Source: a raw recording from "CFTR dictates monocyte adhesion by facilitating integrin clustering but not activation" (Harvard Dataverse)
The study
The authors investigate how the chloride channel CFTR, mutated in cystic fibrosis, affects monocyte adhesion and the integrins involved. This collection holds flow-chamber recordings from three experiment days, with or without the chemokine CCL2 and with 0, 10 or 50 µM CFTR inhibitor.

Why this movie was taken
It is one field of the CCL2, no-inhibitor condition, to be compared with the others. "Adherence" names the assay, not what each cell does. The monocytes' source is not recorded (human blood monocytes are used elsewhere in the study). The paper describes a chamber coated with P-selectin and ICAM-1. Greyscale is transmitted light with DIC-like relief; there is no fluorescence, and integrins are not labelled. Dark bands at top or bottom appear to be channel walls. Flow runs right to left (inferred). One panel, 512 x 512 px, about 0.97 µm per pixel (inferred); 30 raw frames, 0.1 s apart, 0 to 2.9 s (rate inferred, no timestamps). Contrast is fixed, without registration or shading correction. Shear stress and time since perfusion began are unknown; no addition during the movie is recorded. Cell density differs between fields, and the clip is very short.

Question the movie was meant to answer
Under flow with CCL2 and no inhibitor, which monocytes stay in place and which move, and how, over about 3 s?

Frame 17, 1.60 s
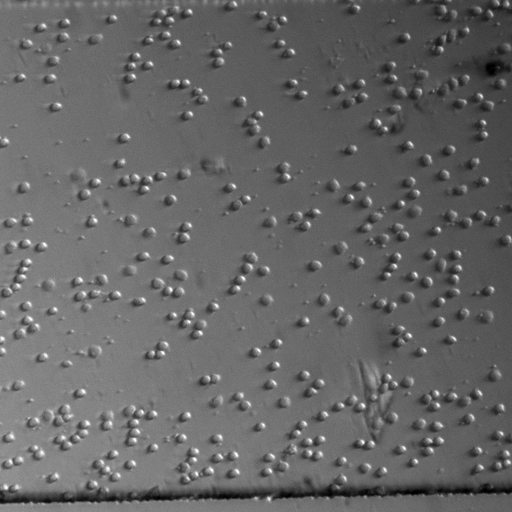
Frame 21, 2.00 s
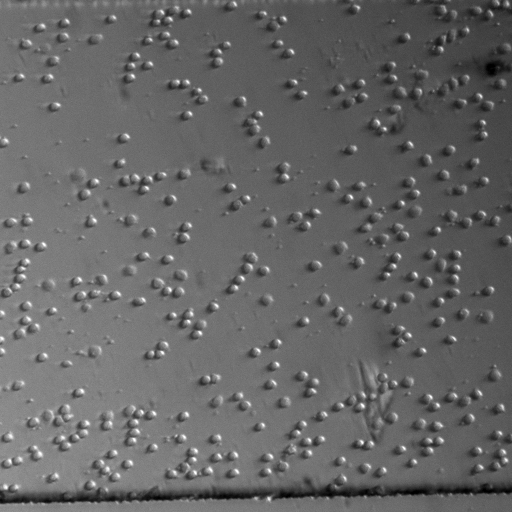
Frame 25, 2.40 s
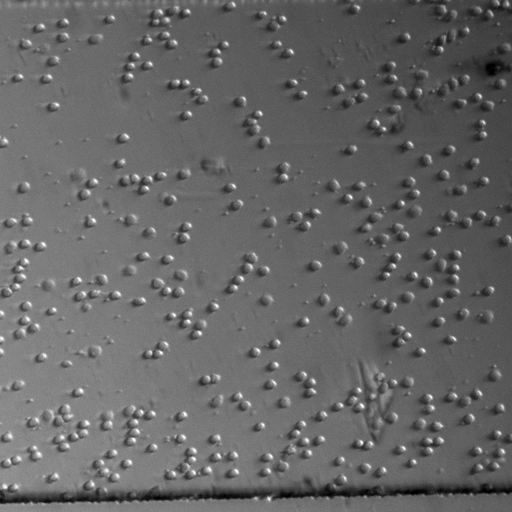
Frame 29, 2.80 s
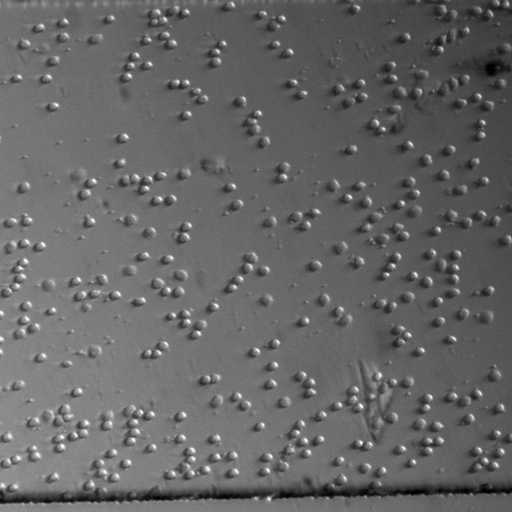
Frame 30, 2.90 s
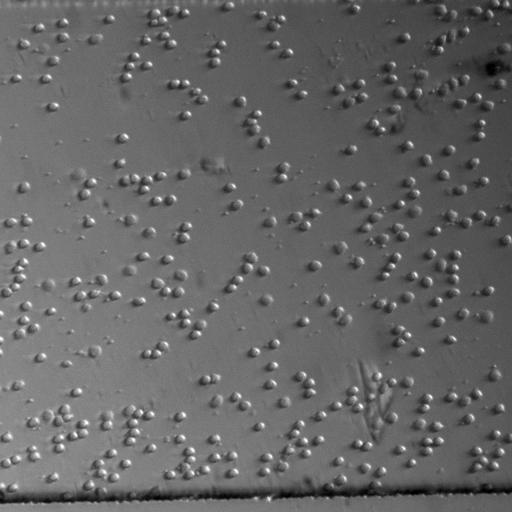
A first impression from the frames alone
Cells just released were recaptured beside already attached cells, while free-stream cells were not caught. Frames: streaks link two vacated places to cells that appear among holders about 70-80 µm downstream. The 2.5 s cell sits on the downstream side of its holder. Cells crossing at about 1.5-1.9 mm/s were not caught. Established knowledge: adherent leukocytes can help capture passing cells, by cell-cell bonds or by altered flow. Inference: a released cell stays close to the surface, so it can be caught by the next holder. Retention would then be a relay between holders, and would depend on cell density as well as on integrin state, which could confound comparison between conditions of different density.

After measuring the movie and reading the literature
Some torn-off monocytes stop again beside neighbours
In one 3-second movie, two of three monocytes torn off the surface by flow stopped again within about 0.2 s, next to other attached cells some 70-80 µm downstream; over six movies only 4 of 11 such releases ended this way, so a relay between attached cells is not shown.

First, what is missing. The tests that would establish a relay - faster imaging, selectin or PSGL-1 blocking, inert beads as holders - cannot be run on these files. The two that could be run did not support it: released versus free-stream cells in this movie (2 of 3 against 0 of about 5 caught, p=0.11), and dense versus sparse fields (3 of 6 against 1 of 5, p about 0.55 by hand, confounded with CCL2).

What is seen is narrower. In frame 19 a cell at (434,397) leaves, and its blur leads to a point ~71 µm downstream, where in frame 20 it sits beside a stationary cell. In frames 24-25 the upper cell of a slanted pair leaves. Its streak bends just before the next attached cell, it is out of focus there, and by frame 27 it rests on that cell's downstream side; it landed ~79 µm from its start. The streaks make newcomers unlikely. Raw frames show the cells, and drift is at most half a pixel, so processing did not create them.

Against the reader's contrast, a third cell, at (317,456), was released in frame 18 and left the field although 14 attached cells lay near its lane. It reached ~1.5 mm/s, like the free stream. Along the lanes of the two recaptured cells, 53-71% of positions lie beside a cell anyway.

In five other movies recapture beside a neighbour appears in two, one with and one without CCL2. Overall 4 of 11 releases were recaptured and 7 escaped, one of these too near the edge to judge. Two movies showed no release. One cell entering as a streak was also caught beside attached cells, so passing cells can be caught. All four recaptures ended beside a cell (chance 0.06, threshold chosen afterwards): a hint only.

The best explanation is ordinary near-wall re-attachment with chance contact (~70%). The E2 path looks like a collision and climb-over, but cause and bond type are untested. Capture helped by cell-cell bonds or shelter remains possible (~25%). The nearest opened paper, PMC8113856, describes secondary capture of neutrophils by attached neutrophils; PMC3281875 describes capture on the downstream side of adherent neutrophils. What is left is only that the stopping cells had visibly just been released. The source paper could not be opened; the record does not mention it.

That cell density might confound comparisons between conditions is a fair caution, but these few events do not show it.

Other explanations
1. Capture aided by cell-cell bonds or hydrodynamic shelter, a true relay (~25%). FOR: downstream landing in E2; 4 of 4 stops beside cells. AGAINST: 7 of 11 escaped, three of them past several cells; E1 landed upstream of its holder; high chance expectation.
2. The stopped cells were newcomers (~3%). AGAINST: streaks joining the vacated and filled sites.
3. Imaging artefact (<2%). AGAINST: drift <=0.5 px, neighbours stationary, cells visible in raw frames.
A long membrane tether is a possible variant of the main explanation (~5% within it): published tethers are 2-30 µm (PMC4928115 abstract), shorter than 71-79 µm, and none is resolved here.

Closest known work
Nearest: PMC8113856 (opened, passages): homotypic 'secondary capture' of a neutrophil from the stream by a rolling or arrested neutrophil via L-selectin and PSGL-1. Same: a moving leukocyte stops at an attached one. Differs: neutrophils, cells from the stream, bond named.
PMC3281875 (opened, passages): moving tumour cells tend to be captured on the downstream side of an adherent neutrophil, ascribed to reduced drag and transient contact. Same: the landing side in E2. Differs: tumour cells; E1 landed upstream.
PMC4928115 (not opened, abstract): breaking tethers give neutrophils forward microjumps. Differs: scale, no neighbours.
PMC8230032 (not opened): review of neutrophil tethers; no recapture in the abstract.
PMC13685610 (opened, passages): related monocyte/integrin study; no recapture in the passages read.
Left as new: only that the stopping cells had visibly just been released, in 4 events. No paper found measures this, within ten searches of an open subset.

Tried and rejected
Automated streak-end detection was unreliable beside rolling cells, so streak ends and landing points were read from residual images, unblinded. Tracking missed E1's departure; the persistence test recovered it, so other releases may also have been missed. Most automatic 'arrivals' were slow rolling, debris or wall flicker. A suspected catch of the y~145 free-stream cell at the left edge was rejected: a resident moved off the edge. Not possible here: faster imaging to confirm identity, selectin or PSGL-1 blocking, inert-bead holders, cell height.

